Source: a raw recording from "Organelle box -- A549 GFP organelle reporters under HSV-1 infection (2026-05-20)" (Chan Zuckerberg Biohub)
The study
Live human A549 lung adenocarcinoma cells, each well carrying one GFP-tagged organelle marker, were left uninfected or given mCherry-tagged herpes simplex virus 1 (HSV-1) at MOI 3 and imaged on a spinning-disk confocal. The collection lets organelles be compared with and without virus.

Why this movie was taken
It is one of 16 fields from infected RAB11A well C5; 9 uninfected fields come from well D5. It was not chosen for what it shows. Top left: GFP-RAB11A (recycling endosomes), a maximum projection that may not span the cells' whole depth. Top right: label-free phase, one plane. Bottom left: viral mCherry, which fills infected cells, one plane. Bottom right: Hoechst (DNA), one plane. Eight frames, at 0, 3, 6, 9, 12, 15, 18 and 21 h after virus was added; 0.349 µm per pixel. Cells can move, divide or detach unseen between frames. Contrast is fixed, with gamma 0.7 for fluorescence; the brightest parts can saturate. Bleaching, drift and focus are uncorrected. Fields of one well may overlap and are not independent replicates.
Question the movie can be used to ask: do the RAB11A signal, viral mCherry, nuclei and cell shape change over 21 h after virus is added, and if so, when and in which cells?

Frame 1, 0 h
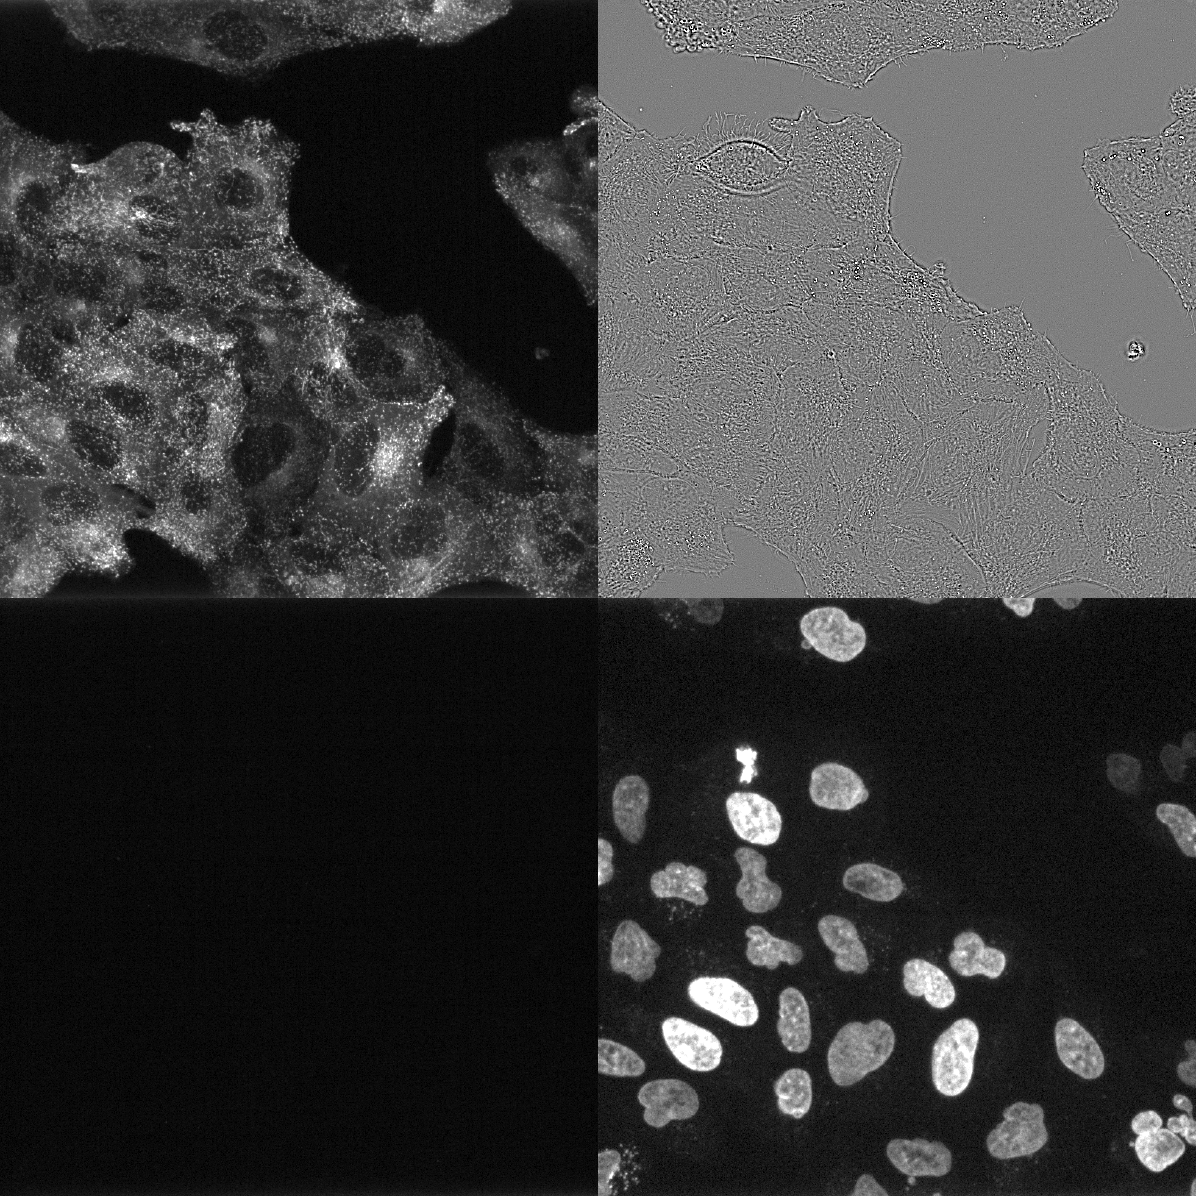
These A549 epithelial cells sort internalised membrane through recycling endosomes, where RAB11A recruits motors and tethers that return receptors and lipids to the plasma membrane. From other work, HSV-1 delivers its genome to the nucleus, replicates and packages DNA there, then acquires its final envelope from cytoplasmic membranes. Endocytic membranes have been implicated in that wrapping and RAB11 in virus production, so the movie probes whether this compartment is reorganised as infection advances.

For now the cells look like a growing, uninfected culture. Viral mCherry is at background everywhere, as expected before viral gene expression; this does not show which cells have taken up virus. GFP-RAB11A marks abundant scattered puncta that spare the nuclei, with denser juxtanuclear patches in some cells, probably the pericentrosomal recycling compartment, and accumulations at some free margins. RAB11A level varies from cell to cell, so each cell is its own best baseline.

The cells form flat, spread islands beside open substrate. One near the upper edge has rounded up around compact, intensely Hoechst-stained chromosomes, so it is probably in mitosis. Most other nuclei have finely textured interphase chromatin, but several are lobed and a cluster at the lower right looks fragmented, so irregular nuclei here predate any viral effect.

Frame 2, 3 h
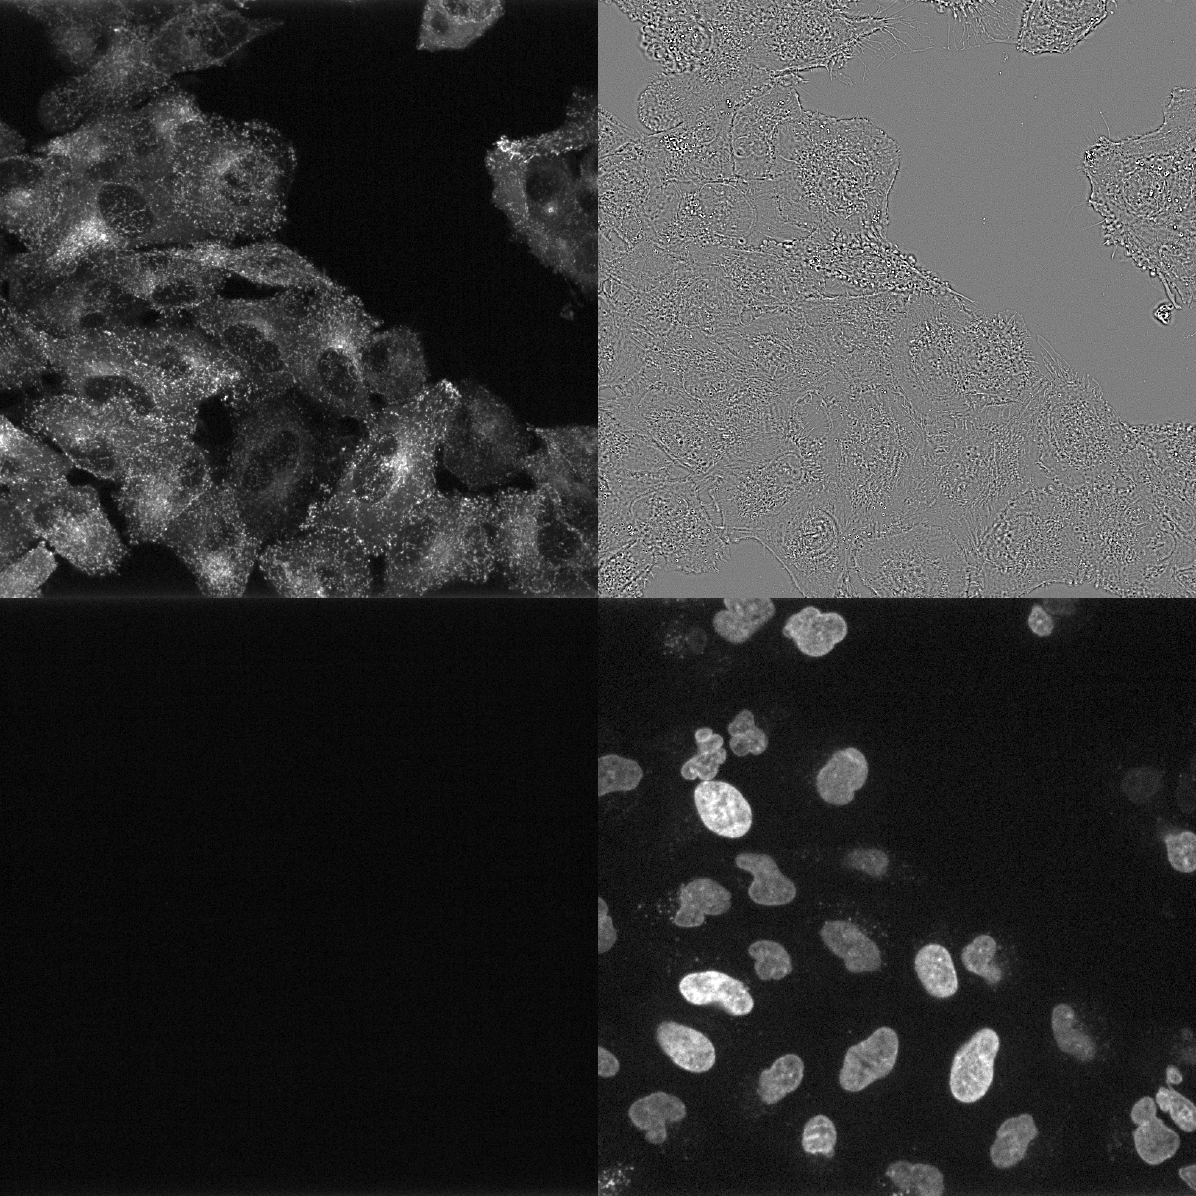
The rounded cell near the upper edge has apparently finished dividing: its condensed chromosomes have been replaced by two smaller, dimmer, lobed nuclei side by side among flattened cells. This supports the mitosis reading. The daughters are probably in early G1, with nuclear envelopes re-formed around unevenly decondensed chromatin, though division itself fell between frames.

Viral mCherry remains at background in every cell. Entry and immediate-early expression can occur within 3 h in other HSV-1 work (ICP4 foci at 2 h in Vero cells, PMC6832731), so infection may be under way before enough reporter has accumulated.

The islands are less tightly spread. Gaps have opened between several neighbours, margins have moved, and some edge cells have coarser phase texture, suggesting retraction and thickening. Uninfected fields from the sister well instead cover slightly more substrate over these hours, so an early response to the inoculum is likelier than ordinary motility, though one well cannot exclude a handling difference. RAB11A endosomes remain scattered puncta with juxtanuclear patches, some looking more compact, probably as cells narrow. Most nuclei have dimmed, but uninfected nuclei dim too, so stain bleaching or redistribution is likelier than DNA loss.

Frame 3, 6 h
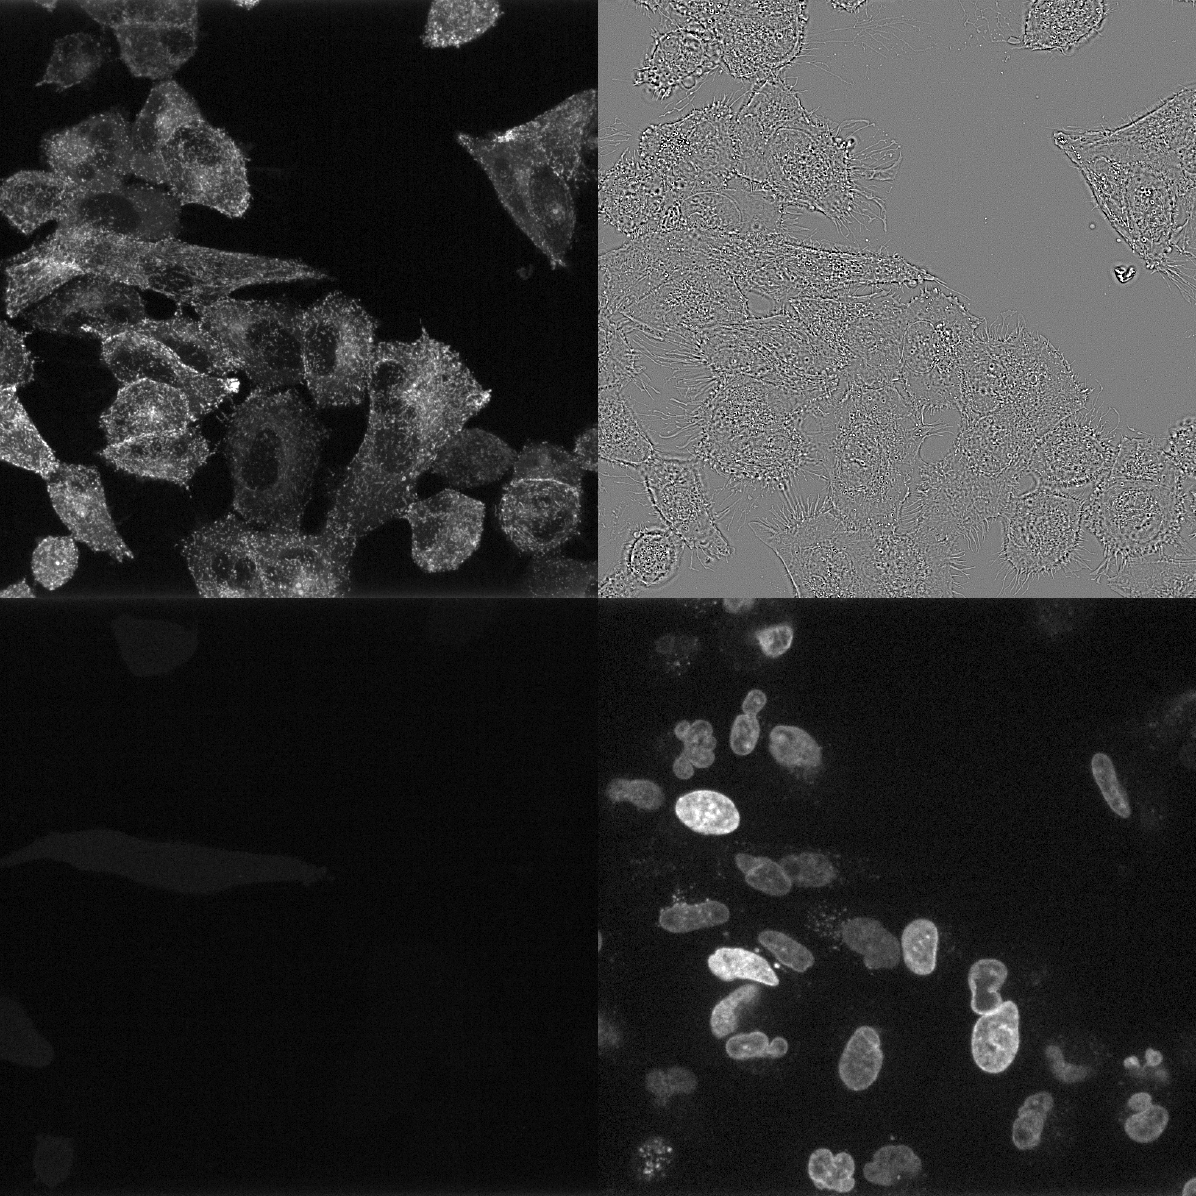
Infection has now reached detectable viral gene expression in a minority of cells. Faint mCherry fills a long spindle cell across the left island, one near the upper edge and two at the lower left, one of them rounded; a cell at the upper right margin is fainter still. This staggered onset probably reflects differences in virus dose and entry time; dark cells may still be infected.

The retraction seen at 3 h has become widespread. Islands break apart and cells narrow, leaving radial retraction fibres on the substrate, so adhesion sites outlast the withdrawing cell body. Cell cover has dropped by about a quarter since 0 h, while uninfected fields have gained cover. mCherry-dark cells retract too, so in this well retraction precedes detectable reporter.

RAB11A endosomes become relatively more abundant near cell margins, a shift absent from uninfected fields, while juxtanuclear patches persist in some cells and streaks follow the spindle cell's long axis, probably along microtubules. Cell thickening could itself brighten edges in projection. A few nuclei show Hoechst-bright rims around dimmer interiors, consistent with viral replication compartments pushing chromatin outward. One belongs to the mCherry-positive cell near the upper edge; another, in the right island, lies in a cell whose mCherry is barely above background. Nuclear folding or focus could contribute.

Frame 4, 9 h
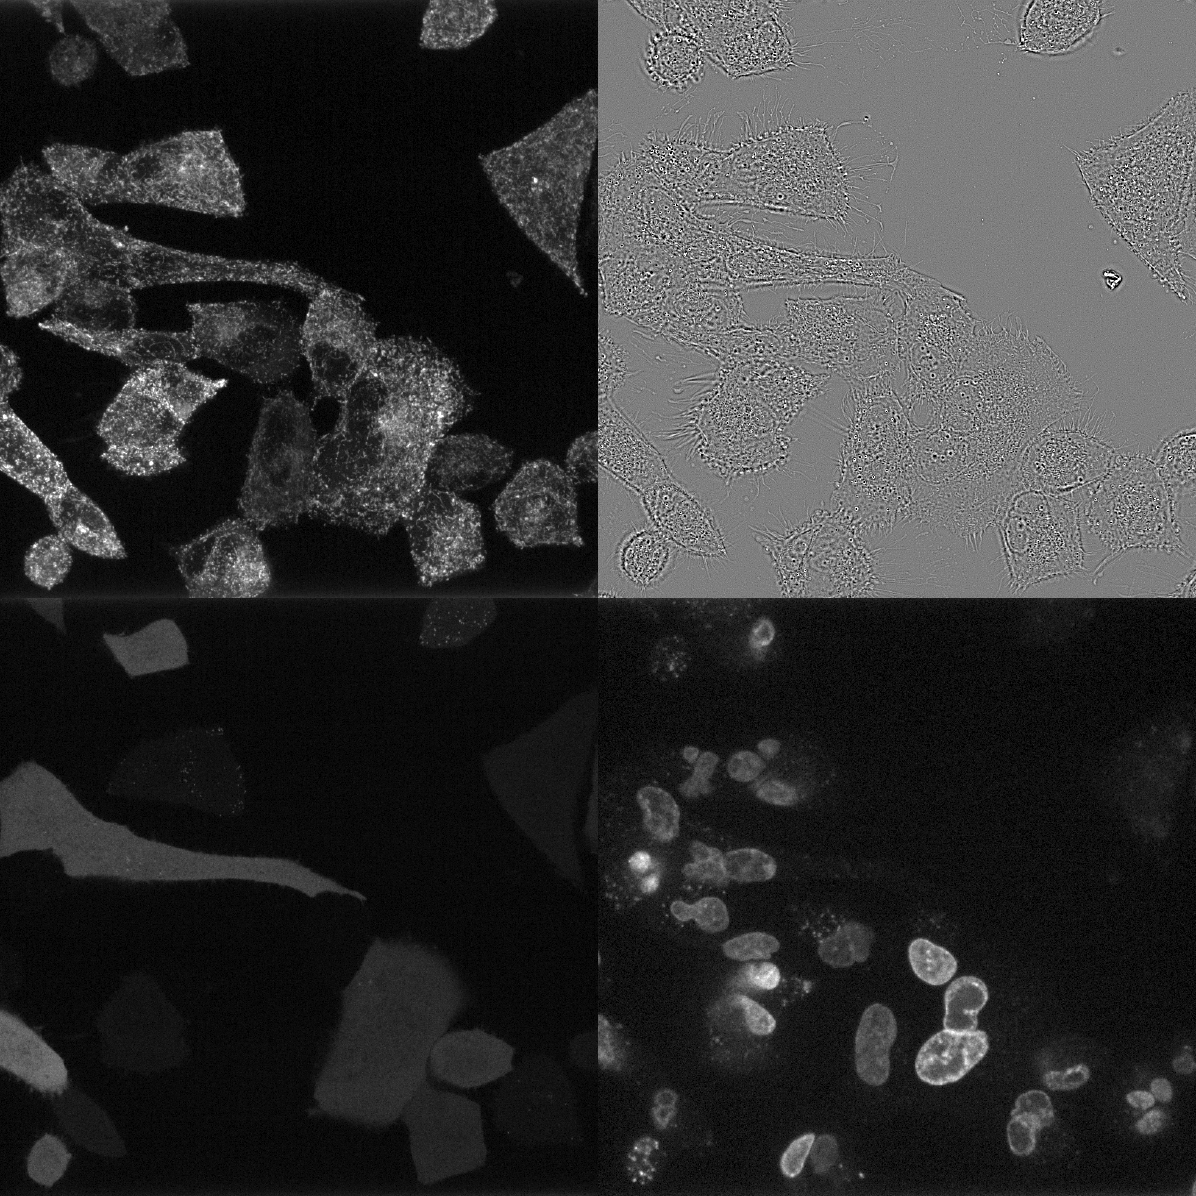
Viral gene expression is now ramping up and appearing in more cells. mCherry brightens strongly in the cells that were faint at 6 h and appears in a large cell or cell pair in the right island, its neighbours and, weakly, elsewhere. The staggered onset persists. Three dim cells, an upper one, one at the upper right margin and the oval cell at the lower right, also carry mCherry specks. None were visible at 6 h, so newly made viral material or reporter in vesicles is likelier than pre-existing autofluorescence.

The two adjoining nuclei in that large mCherry-positive area now have sharper Hoechst-bright rims; one has a dim interior, the other coarsely clumped chromatin. One was already rimmed at 6 h, before clear mCherry, so infection becomes a likelier explanation: viral replication compartments probably displace host chromatin outward. Uniform mCherry across both suggests shared cytoplasm, but not whether they fused.

RAB11A endosomes there are dispersed, coarse puncta around a central patch. The spindle cell narrows and loses many streaks, while the triangular cell loses its bright tip accumulation. mCherry-dark cells vary too, so no infection-specific RAB11A pattern is established. Retraction continues unevenly, with several contacts intact.

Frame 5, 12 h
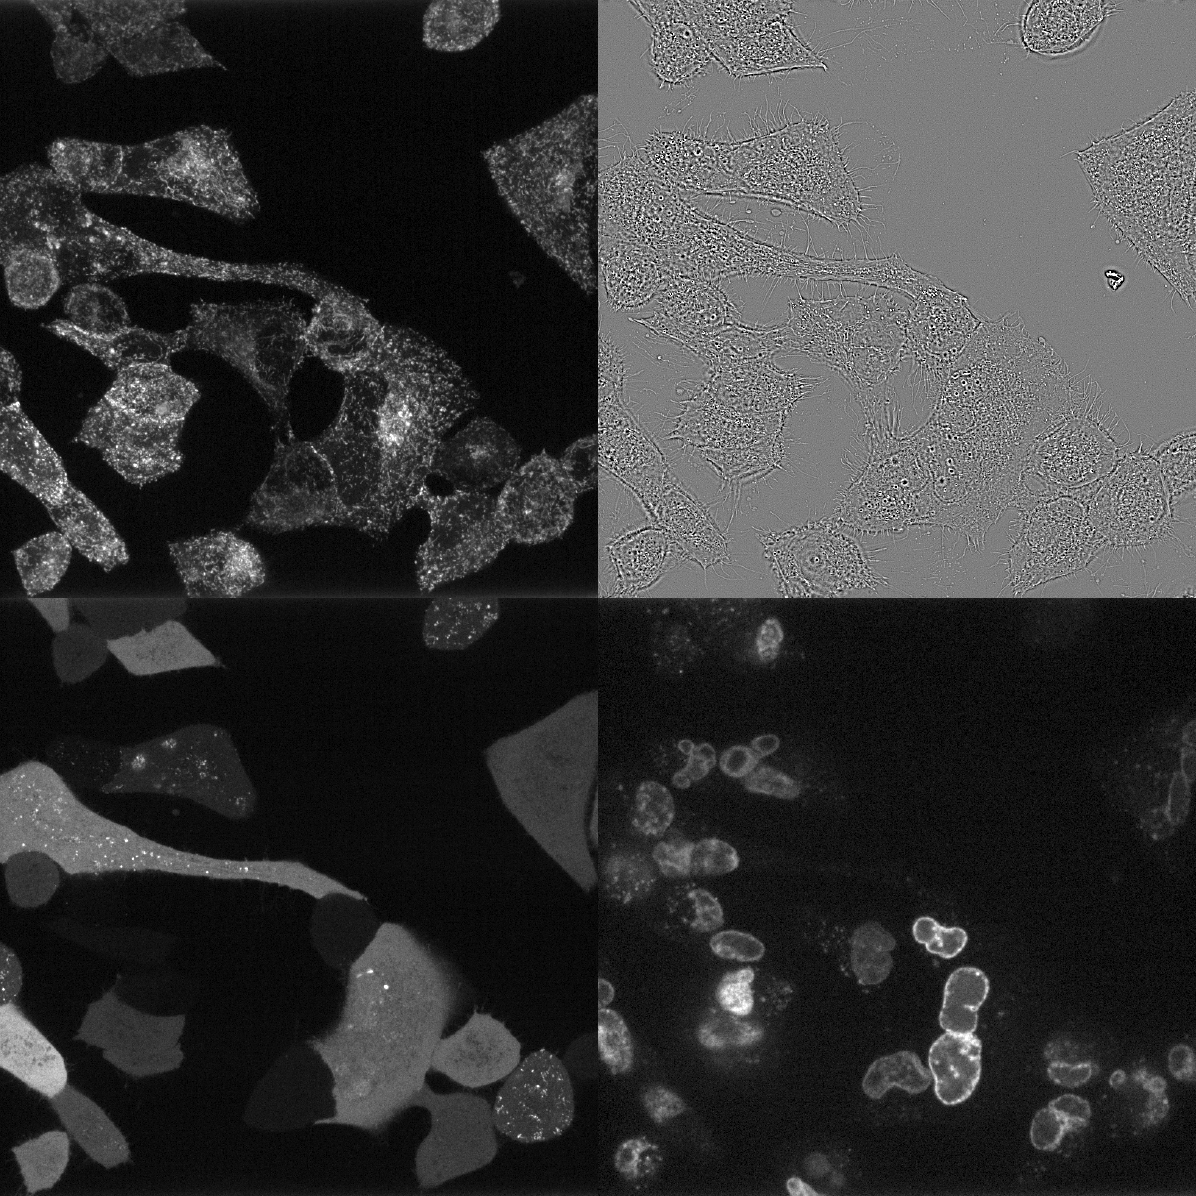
Viral gene expression is rising almost everywhere, with cells still out of step. mCherry has brightened in the spindle, large island and triangular cells, and reaches weak levels in several previously dark ones.

The large cell's adjoining nuclei now have thin Hoechst-bright rims around smoother interiors; the lower one has lost much of its clumping, as expected if viral replication compartments have expanded and merged. The rounded cell at the spindle's tip changes from speckled to rimmed chromatin while its mCherry is barely visible. In the upper pair, evenly stained lobed nuclei become hollow rings while mCherry is still weak, so nuclear remodelling may precede strong reporter signal. Granular mCherry fills two of those ring centres, probably reporter gathering in replication compartments. Other new puncta are cytoplasmic and could be viral assemblies or reporter in lysosomes.

RAB11A endosomes gather into a brighter juxtanuclear patch in the large cell and a broader central one in the triangular cell, perhaps through dynein-driven clustering or reduced outward transport. A dim-mCherry upper cell, whose ring nuclei suggest it is infected, has such a patch too, so clustering does not scale with reporter.

Some cells round and an island gap widens, yet the rounded lower-left infected cell partly respreads, so rounding is not one-way.

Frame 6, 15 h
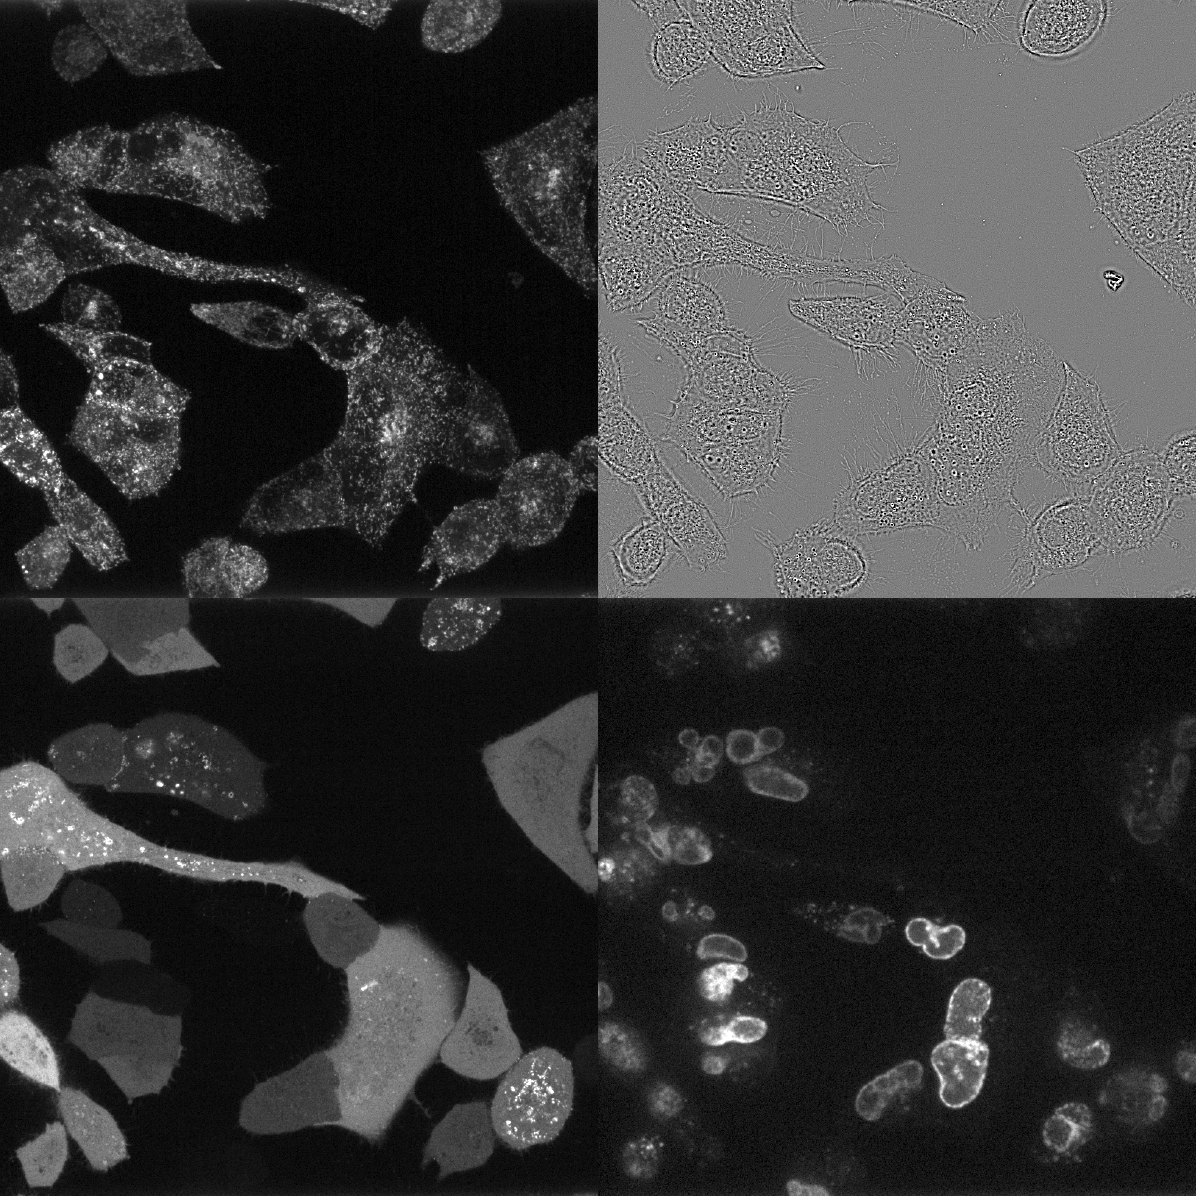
Viral gene expression is still spreading through the culture by asynchronous onset. The rounded cell at the spindle's tip, already rimmed at 12 h, now fills clearly with mCherry, supporting the idea that chromatin remodelling can precede strong reporter. The neighbour on the large cell's lower-left flank also brightens about fourfold while its chromatin shifts toward the nuclear edge, and a left-island nucleus becomes rimmed. The large cell's upper nucleus looks more granular again, so smoothing is not steadily progressive, though focus could contribute.

mCherry puncta multiply and brighten in the spindle, an upper cell and especially an oval cell at the lower right, probably as reporter collects in lysosomes or viral assemblies.

A nearly mCherry-dark cell in the central gap has lost its lower contacts and shrunk into a narrow spindle with a smaller, folded nucleus, so contraction does not track reporter level. The large cell's right-hand neighbour spreads instead, by about a quarter. RAB11A clustering diverges between cells: the large cell's central patch fades, the triangular cell's tightens into a brighter clump, and a small left-island cell that has only just gained mCherry forms a bright juxtanuclear patch.

